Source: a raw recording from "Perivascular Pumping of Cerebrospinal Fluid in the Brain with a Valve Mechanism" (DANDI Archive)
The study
The authors image penetrating branches of the middle cerebral artery in living mice by two-photon microscopy, at two depths (0 and 100 µm), while puffing air on the whiskers to study functional hyperemia, the blood-flow response to neural activity. They ask how arterial wall motion could move cerebrospinal fluid along the spaces around these vessels.

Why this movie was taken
It is one of many similar recordings across mice and depths, not chosen for what it shows, so it may be uneventful. The mouse is a 104-day-old C57BL/6JRj male. FITC dye in the blood (excitation 910 nm) makes vessel lumens bright, so lumen width reports diameter; fluid and tissue around vessels are not labelled. One grayscale panel: the round profile near the centre is the penetrating artery in cross-section; the other vessels are not identified. Depth is taken as 100 µm from the session name, although the file's stock description says 0 µm. Baseline 0 to 30 s, air puffs 30 to 60 s (protocol timing), no stimulus 60 to about 91 s. Each frame averages 30 raw frames (about 0.5 s), so heartbeat pulsation is not resolved. Contrast is fixed, motion and bleaching are uncorrected, comb-like edges are a scan artefact, and scale is not recorded.

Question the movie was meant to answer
Does the diameter of the penetrating artery at this depth change during or after whisker stimulation, and if so, when and how?

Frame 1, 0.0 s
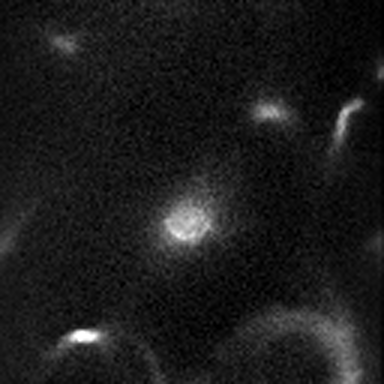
The penetrating artery is at rest in the baseline period, before any air puff, carrying blood from the brain surface down into the cortex. Its round lumen is filled with FITC-labelled plasma, and this plasma column is the only part of the artery we see. From other work, the lumen is lined by endothelium and ringed by contractile smooth muscle, outside which lie a fluid-filled perivascular space and astrocyte endfeet; here all of these fall in the unlabelled dark surround. The faint halo is probably scattered or out-of-focus dye, so it should not be read as perivascular fluid.

Smooth muscle tone sets the diameter. In whisker cortex, active neurons and their partners typically relax that muscle within a few seconds, widening the artery and raising flow; a widening wall could also displace the fluid beside it. The puffs at 30 s will test whether this happens here.

The lumen is roughly four times wider than the thin, bent vessel nearby, which is probably a capillary. Its plasma column ends bluntly just past the bend, and dye reappears on the same path at the field's edge, so blood cells may already be lodged in the gap, unless the vessel dips out of focus there. The broad, curved vessel and the blurred segments are other vessels partly out of the focal plane. One frame cannot show whether the artery's tone is steady, so spontaneous diameter swings before stimulation will be the yardstick for any response.

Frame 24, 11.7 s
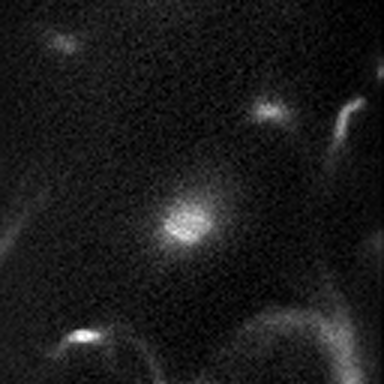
The penetrating artery holds a steady resting tone through these first 12 s of baseline. Its lumen stays within about 2 to 3% of its mean diameter, with at most a drift of 1 to 2% toward a narrower width, so its smooth muscle is probably holding a nearly constant level of contraction. In other work, cortical arteries often swing spontaneously over roughly ten seconds (vasomotion); any such swing here is no more than a percent or two.

The mottling inside the lumen rearranges between frames, which could come from unlabelled red cells passing through the plasma but is hard to separate from noise.

The thin, bent vessel, probably a capillary, stays interrupted throughout: its plasma column ends bluntly just past the bend, followed by a dark stretch and then dye at the field's edge. A blood cell or cell train standing still for at least 12 s would explain that, though so far a fixed dip out of focus would look the same.

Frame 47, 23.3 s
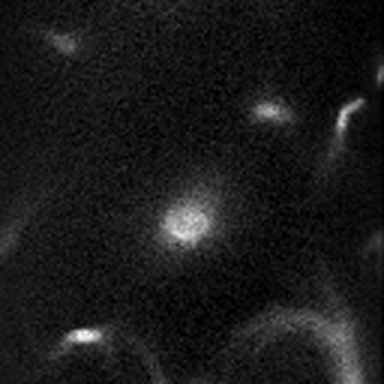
The penetrating artery keeps its resting tone through 23 s, still before any air puff: its lumen stays round and within about 2 to 3% of its mean diameter. Its smooth muscle is therefore probably still balancing blood pressure with steady contraction, and slow vasomotion, if present, is no more than a percent or two. This quiet stretch makes the baseline useful, because a lasting widening after 30 s would stand out from it.

The thin, bent vessel, probably a capillary, briefly opens. At 14.2 s plasma fills its dark stretch in a single half-second frame, making one continuous column to the field's edge; by 14.7 s the gap is back. The new gap's far end lies slightly nearer the bend, and the limb below the bend is now sharp over a shorter length. Lodged blood cells probably moved on and others lodged in nearly the same place. The neighbouring vessels do not jump at that moment, so a focus change is less likely. This happens without stimulation and without a change in the artery's width.

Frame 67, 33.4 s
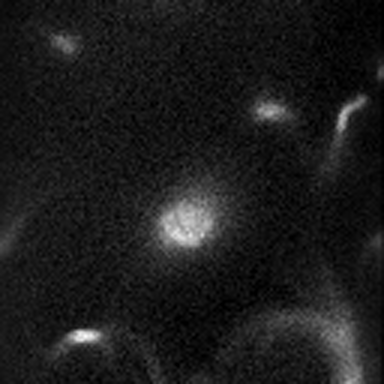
The penetrating artery is now dilating, and the timing fits functional hyperemia. Its lumen keeps its baseline width through 32.4 s, is about 4% wider at 32.9 s and about 13% wider at 33.4 s, roughly 3 s after the scheduled start of the puffs. The lumen widens equally along its long and short axes while the artery's centre stays nearly in place, as expected if the encircling smooth muscle relaxes. The neighbouring vessels keep much the same width and focus, so a depth shift or brighter dye is a less likely explanation.

In other work, active neurons and their partners release signals such as nitric oxide and potassium, which lower smooth muscle calcium and let blood pressure stretch the wall. Those signals are not visible here, and a startle or movement by the mouse could contribute. Later frames must show whether the widening lasts. The outward wall motion could push on perivascular fluid, but that fluid is unlabelled.

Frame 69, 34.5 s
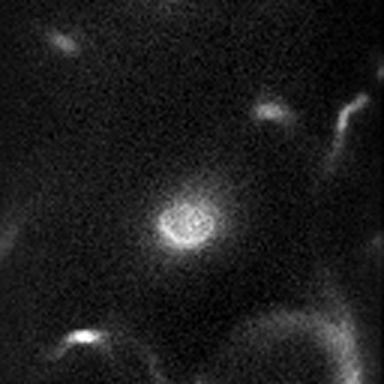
The penetrating artery is still dilating. Its lumen goes from about 13% above baseline diameter at 33.4 s to 18% at 34.0 s and 20% at 34.5 s, so the widening is slowing but not finished. The smooth muscle is therefore probably still relaxing, about 4.5 s after the scheduled start of the puffs, with the wall moving outward fastest between 32.9 and 34.0 s.

At 34.5 s the lumen shows a brighter rim, strongest along one side, around a dimmer, mottled core. In flowing blood, red cells, which exclude the dye, concentrate centrally and leave a plasma-rich layer beside the endothelium; that could explain the rim. A slight tissue shift during the dilation could also have sharpened it, since the artery's centre and its neighbours move very slightly at the same time. The rim is only a little stronger than it sometimes is at rest.

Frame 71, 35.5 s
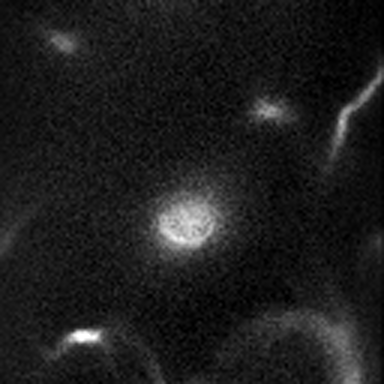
The penetrating artery reaches its widest, about 22% above baseline diameter at 35.0 s and 21% at 35.5 s, about 5 s after the scheduled start of the puffs. Its cross-section is then nearly 1.5 times its resting area. The climb has stopped, so smooth muscle relaxation and the wall's stiffness now probably balance blood pressure at this new width. The bright rim is still visible along one side, but it does not identify a plasma layer.

The thin, bent vessel, probably a capillary, opens at the same moment. Its upper limb has ended bluntly since 14.7 s, with dye beyond the gap; by 35.0 s plasma fills the gap, and it stays continuous at 35.5 s. A blood cell or cell train probably stood there for about 20 s and then moved on. The release comes about 2 s after the artery began to widen, so higher pressure downstream could have helped, but this vessel also opened briefly before any stimulus and no connection to the artery is visible. Faster capillary flow cannot be inferred.

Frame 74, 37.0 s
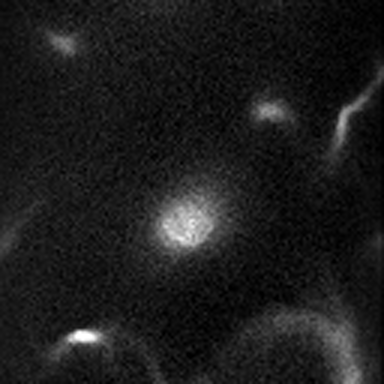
The penetrating artery has passed its peak and is regaining tone, although the scheduled puffs continue. Its lumen narrows in nearly every frame, from about 21% above baseline diameter at 35.5 s to 19% at 36.0 s, 17% at 36.5 s and 15% at 37.0 s. The plateau was therefore brief, about a second. Recontraction of the smooth muscle during continued stimulation fits other work in which arteries peak early, within about 5 s (PMC9780254), although in that work a sustained stimulus then widened them further. The decline, 3 to 4% per second here, is several times slower than the rise.

The bright rim breaks up from 36.0 s as the lumen narrows, leaving evenly mottled plasma signal. Because it fades together with the dilation and a slight return of the tissue, neither a flow-related plasma layer nor a position effect can be chosen. The thin, bent vessel remains continuous, but plasma signal in its upper limb is roughly halved at 37.0 s, so cells may be entering that stretch again.

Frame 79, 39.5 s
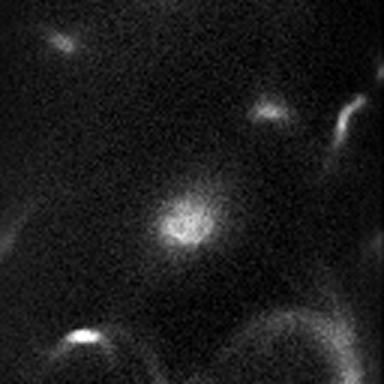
The penetrating artery keeps regaining tone while the scheduled puffs continue. Its lumen falls from about 15% above baseline diameter at 37.0 to 37.5 s to 12% at 38.0 s and about 8% by 39.5 s, losing more than half of the peak dilation in about 4.5 s. It has not settled yet. Steady smooth muscle contraction, as the neural or vasodilator drive weakens, would explain this, though neither is visible; the lumen narrows along both axes and the neighbouring vessels do not, so a depth change is unlikely to be the main cause.

The thin, bent vessel, probably a capillary, loses plasma signal from part of its upper limb at 37.5 s, and the gap lasts through 39.5 s. The limb ends bluntly and a dye spot remains beyond, in nearly the place where the earlier gap stood. A blood cell or cell train stalled for at least 2 s fits. Its recurrence at nearly the same site suggests a spot where cells lodge, but a local tilt out of focus remains possible.

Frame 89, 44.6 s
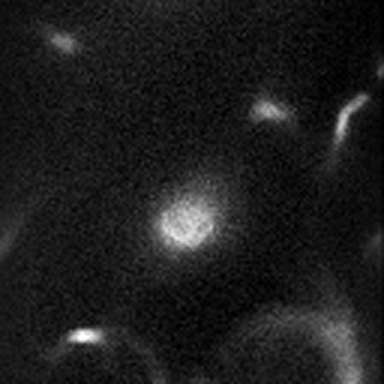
The penetrating artery nearly returns to rest, then dilates a second time. From 39.5 to 43.6 s its lumen narrows slowly from about 8% to 3% above baseline diameter, so smooth muscle has regained almost all of its resting tone while the scheduled puffs continue. It then widens abruptly, to about 12% by 44.1 s and 17% by 44.6 s, as fast as in the first response. A second bout of smooth muscle relaxation explains this: it is present in successive frames, equal along both axes, and the neighbouring vessels neither widen nor shift with it. What set it off is not visible; a renewed burst of neural drive or a movement by the mouse are both possible, since fidgeting is a strong driver of blood-flow changes in awake mice (PMC8802326).

The thin, bent vessel still has its gap, now lasting about 7 s, with the dye spot still visible beyond it. In other work most capillary stalls last less than about 8 s and a subset of capillaries stall repeatedly (PMC10495839), so this fits, though a local dip out of focus is not excluded.

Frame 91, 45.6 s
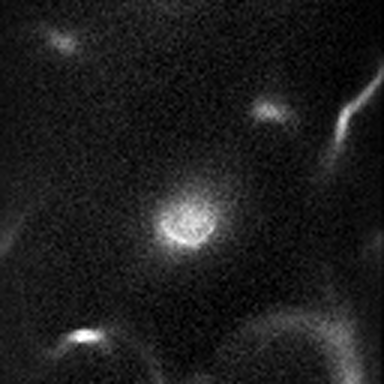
The penetrating artery reaches the peak of its second dilation, about 19% above baseline diameter at 45.1 s and 20% at 45.6 s. This is almost as large as the first peak about 10 s earlier and far outside the baseline flicker, so its smooth muscle has relaxed nearly as fully again. The lumen took only about 2 s to get there from near-resting width. Its bright rim returns along the same side, as it did at the first peak, so it may belong to the dilated state, but a slight tissue shift accompanies both peaks and could also produce it.

The thin, bent vessel, probably a capillary, regains a continuous plasma column. The gap in its upper limb, present since 37.5 s, is filled by 45.1 s and stays filled at 45.6 s. A segment drifting into focus should brighten gradually from a blurred state, whereas this one went from a blunt end to a crisp, narrow lumen within about half a second, so a lodged cell or cell train probably dislodged. As at 35.0 s, the release falls near the artery's peak. Higher pressure downstream of dilated arterioles could help free a cell, but two coincidences are weak evidence and no connection to this artery is visible.

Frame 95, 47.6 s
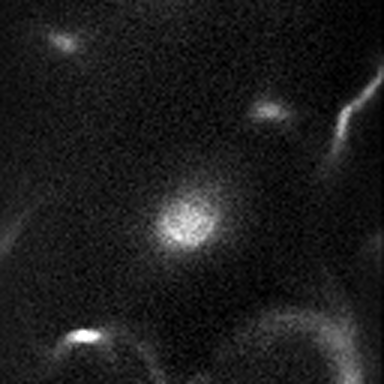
The penetrating artery passes its second peak and starts to narrow about 17.5 s after the scheduled start of the puffs. Its lumen slips from about 20% above baseline diameter at 45.6 s to 17% from 46.1 to 47.1 s, then 13% at 47.6 s. The smooth muscle is probably regaining tone again, as it did after the first peak, so the relaxed state is not held even though puffs are scheduled to continue. Each rise and fall moves the wall, so any push on perivascular fluid would come twice and then reverse, but that fluid is unlabelled.

The bright rim fades over about 1 to 1.5 s into even mottling as the lumen narrows, so its loss cannot separate a plasma layer from a small tissue shift.

The thin, bent vessel keeps a continuous plasma column, dimmer around 46.1 to 46.6 s and bright again by 47.1 s, so cells may pass through the old gap site without stalling there for as long as half a second.

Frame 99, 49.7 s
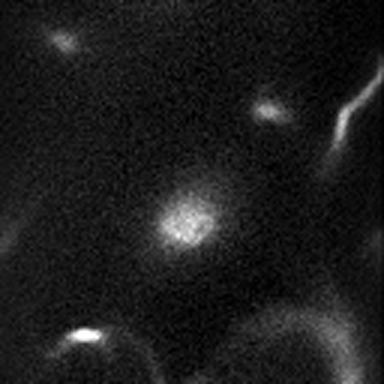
The penetrating artery continues to regain tone, almost 20 s after the scheduled start of the puffs. Its lumen narrows from about 13% above baseline diameter at 47.6 s to 10% at 48.1 s and 8 to 9% by 49.7 s, so half of the second dilation is gone about 3 s after its peak. Slow smooth muscle recontraction explains this better than a depth shift, because the lumen narrows along both axes as it did after the first peak and neighbouring vessels hold their width.

The thin, bent vessel, probably a capillary, keeps a continuous plasma column through its upper limb, now for about 4.5 s since the gap filled, apart from a half-second dimming at 48.1 s. The gap has thus stayed open to plasma while its lower limb and the neighbouring vessels vary slightly. This favours a dislodged blood cell over a focus effect, without proving it.

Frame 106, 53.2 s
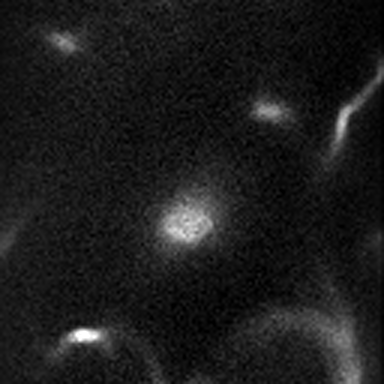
The penetrating artery keeps regaining tone while the scheduled puffs continue. Its lumen narrows steadily from about 9% above baseline diameter at 49.7 s to 6% at 50.7 s, 5% at 51.7 s and 3% at 53.2 s, so the second dilation is almost gone. Slow smooth muscle contraction as the neural or vasodilator drive weakens would explain it, though neither is visible here. The trend is gradual and consistent over about 8 s since the peak, which makes a momentary depth shift a poor explanation. As after the first dilation, the wall moves inward several times more slowly than it moved outward.

The thin, bent vessel, probably a capillary, keeps a continuous plasma column, so the earlier gap has now stayed filled for about 8 s. Its upper limb dims at 53.2 s without breaking.

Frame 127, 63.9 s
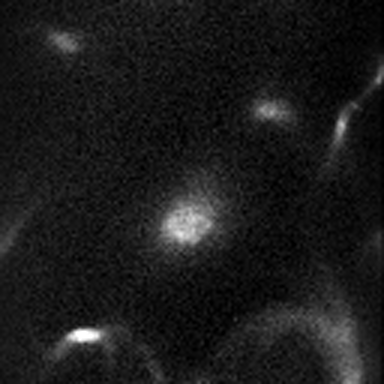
The penetrating artery returns to its baseline width before the scheduled puffs end. The last few percent of the second dilation fade by about 55 s, and the lumen stays within about 2% of baseline from 54.7 to 59.8 s, so its smooth muscle has regained resting tone while puffs are still scheduled. At 60.3 to 60.8 s, as they are due to stop, the lumen widens by about 5%, then subsides to about 0 to 1% by 63.4 to 63.9 s. This small bump lasts several frames but is only a quarter of the earlier dilations, so it may be a weak response or a spontaneous swing. No constriction below baseline appears.

The thin, bent vessel, probably a capillary, again loses dye from the same part of its upper limb: it is continuous though dimming at 54.7 to 55.7 s, blunt-ended from 56.3 to 58.8 s, and refilled at 59.3 s. Plasma signal there then flickers from frame to frame before filling fully at 63.4 s, and at 63.9 s only a faint thread crosses, perhaps plasma slipping past cells. Recurrence fits cells repeatedly lodging at a narrow spot.

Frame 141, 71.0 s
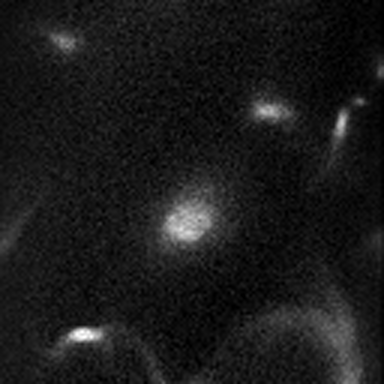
The penetrating artery rests up to about 11 s after the scheduled end of the puffs. Its lumen lies about 2% below its pre-stimulus mean, dipping to about 4% below at 68.4 s and returning to about 1% below by 71.0 s. It had drifted 1 to 2% narrower before the puffs too, so this is a return to resting tone rather than a clear undershoot, with neither a delayed constriction nor a second dilation of any size.

The thin, bent vessel, probably a capillary, loses the faint plasma thread from its upper limb by 64.4 s, and the gap persists through 71.0 s. A second dark stretch lies just above the bend, leaving a small dye spot isolated by the end, as if plasma were trapped between lodged blood cells. Both ends of the far gap creep along the vessel toward the field's edge by more than half a capillary width, while neighbouring vessels stay put. Tissue movement would carry everything together, so slowly sliding cells explain this better than a fixed dip out of focus. Long gaps at this site occur before, during and now after the puffs, so stalls there need not depend on stimulation.

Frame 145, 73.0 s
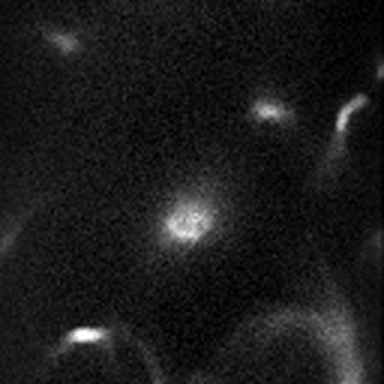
The thin, bent vessel, probably a capillary, clears its latest long gap. The isolated dye spot stays separated from the lower part of the limb through 72.0 s; by 72.5 s a narrow plasma thread runs past it all the way to the dye at the field's edge. At 73.0 s the original gap is filled more brightly, but the stretch beyond the spot is dark again and the column ends bluntly there. Lodged cells probably released within about half a second, and another cell or short train then occupied the farther stretch. Different parts filling and emptying at different moments fits cells moving or lodging in series better than one fixed dip out of focus.

The penetrating artery keeps its width, about 13 s after the scheduled end of the puffs, so this release needs no visible change in its tone. The brighter mottling along its rim at 73.0 s is not a diameter change.

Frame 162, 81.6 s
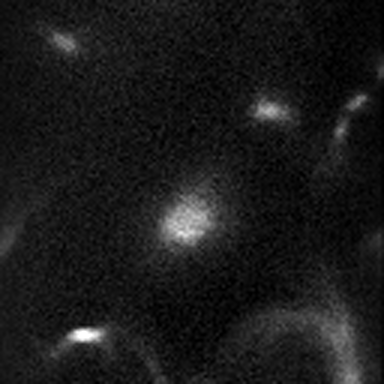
The thin, bent vessel, probably a capillary, is still carrying cells intermittently, about 13 to 22 s after the scheduled end of the puffs. Its far stretch stays dark through 75.5 s, fills with plasma from 76.0 to 77.0 s, then is blunt-ended again by 78.0 s. At 80.1 s a faint thread crosses it, at 80.6 to 81.1 s plasma runs through to the field's edge, and by 81.6 s the column is broken into two dim dye spots around the bend. Cells lodging and releasing in series would explain why plasma leaves different stretches at different times. The far column keeps ending near the same point, which suggests a fixed narrow spot. The neighbouring vessels do not dim at 81.6 s, so the loss of signal is more likely cells in this vessel than tilt out of focus.

The penetrating artery shows no clear change in tone. Its lumen is a few percent broader in the single frame at 81.6 s, with a softer edge, and is back by 82.1 s, so this is not evidence of late dilation. The capillary's changes therefore occur without a visible change in the artery.

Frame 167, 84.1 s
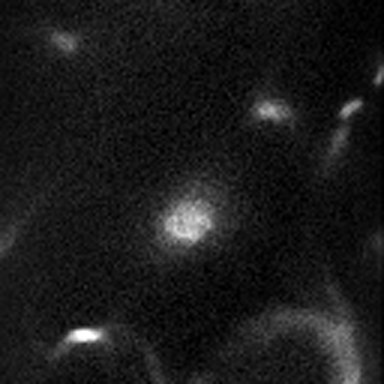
The thin, bent vessel, probably a capillary, briefly clears and then stalls again, about 22 to 24 s after the scheduled end of the puffs. The two separated dye spots at 81.6 s begin to join by 82.1 s, and at 82.6 s one continuous plasma column runs round the bend to the field's edge. By 83.1 s it is broken again: a short, bright plasma segment sits at the bend, with a dark stretch beyond it and a narrow break below, and this pattern holds through 84.1 s. Cells probably moved on, let plasma through for about half a second to a second, and a new set then lodged. The trapped segment and the lower break lie at slightly different places than at 81.6 s, which favours rearranged cells over a fixed out-of-focus dip, although the far gap recurs at about the same site.

The penetrating artery shows no clear change in tone; its lumen keeps nearly the same width, and its crisper, mottled rim at 84.1 s is not a diameter change.

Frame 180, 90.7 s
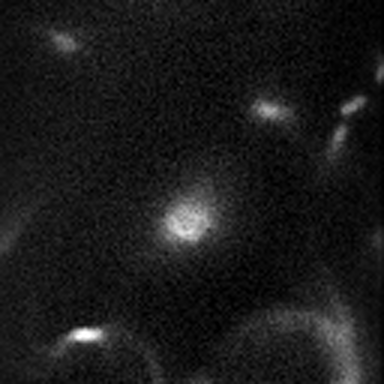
The penetrating artery ends the recording at rest, about 31 s after the scheduled end of the puffs. Its lumen stays within about 0 to 4% below its pre-stimulus mean from 84.1 to 90.7 s, varying only by flicker, so smooth muscle tension and blood pressure are probably near their resting balance. Over the whole movie, the artery dilates twice while puffs are scheduled, by about 22% at 35.0 s and 20% at 45.6 s, each time recovering slowly, and is back at baseline width by about 55 s. After 60 s only a brief bump of about 5% stands out, and no lasting constriction.

The thin, bent vessel, probably a capillary, remains broken into the same pieces throughout: a plasma segment at the bend, a dark stretch beyond and a narrow break below. Cells lodged for over 7 s would fit. In the last second the segment's outer end and the dye beyond the gap both move along the vessel toward the field's edge by up to half a capillary width, while neighbouring vessels hardly move. The lodged cells are therefore probably starting to slide, rather than the tissue shifting.

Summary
The penetrating artery carries blood from the brain surface into the cortex, and its smooth muscle sets its width against blood pressure. In other work, active neurons and their partners relax this muscle. Here the lumen holds its resting width, within 2 to 3%, until about 32.5 s, then widens by about 22% in diameter at 35.0 s, which probably reports smooth muscle relaxation. It narrows at once, to about 3% above baseline by 43.6 s, then dilates a second time, to about 20% at 45.6 s. It is back at baseline width by about 55 s, before the scheduled puffs end. A bump of about 5% at 60 to 63 s is the only later rise, and the lumen ends 1 to 2% below its starting mean, no more than its drift before the puffs.

The thin, bent vessel, probably a capillary, repeatedly loses and regains part of its plasma column, as if blood cells lodge and release. The gap is present for nearly the whole baseline, opening only at 14.2 s, and returns many times to the last frame. Neighbouring vessels do not change when it opens or closes, so focus is a poor explanation.

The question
Yes: the artery at this depth dilates during the scheduled puffs, beginning about 3 s after their scheduled start. It does so in two separate transients of similar size, about 10 s apart, each rising in about 2 s and fading over 8 to 10 s. Dilation is therefore not sustained for the 30 s of stimulation, and recovery is complete by about 55 s. After the puffs there is only the small bump and no clear constriction. Both axes widen together and neighbouring vessels do not, so this is a real diameter change rather than focus. One trial cannot separate neural drive from startle or movement.

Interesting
1. The second dilation has no scheduled trigger. Another recording of the same field shows the same first dilation, about 23%, but no second one, while a different mouse shows a second one peaking near 53 s. The first response is therefore probably evoked and the second probably set off by movement, arousal or uneven neural drive; fidgeting strongly drives blood flow in awake mice (PMC8802326). I am confident of the two peaks and unsure of the cause. Recording whisking, movement and neural activity would test this.

2. The artery widens about 10% per second at onset and narrows several times more slowly, twice in this movie. Relaxation may be a fast shared signal while tone returns as vasodilators clear. In other work, continued whisker stimulation widened arterioles further (PMC9780254), unlike here. Simulations suggest that slow dilations exchange perivascular fluid better than heartbeat pulsations (PMC7441569), but that fluid is unlabelled here.

3. The capillary stalls at nearly the same site before, during and after the puffs, and in another recording of the same field. The ends of one gap creep along the vessel while its neighbours stay still, which supports lodged cells; other work finds a subset of capillaries that stall repeatedly, mostly for less than 8 s (PMC10495839). Two of its openings, at 35.0 and 45.1 s, fall at the artery's two peaks, so raised downstream pressure might free cells, but it also opens without any dilation. My confidence in stalling is fairly high, and in the link to the artery low. Fast line scans of labelled blood cells across many puffs would test it.

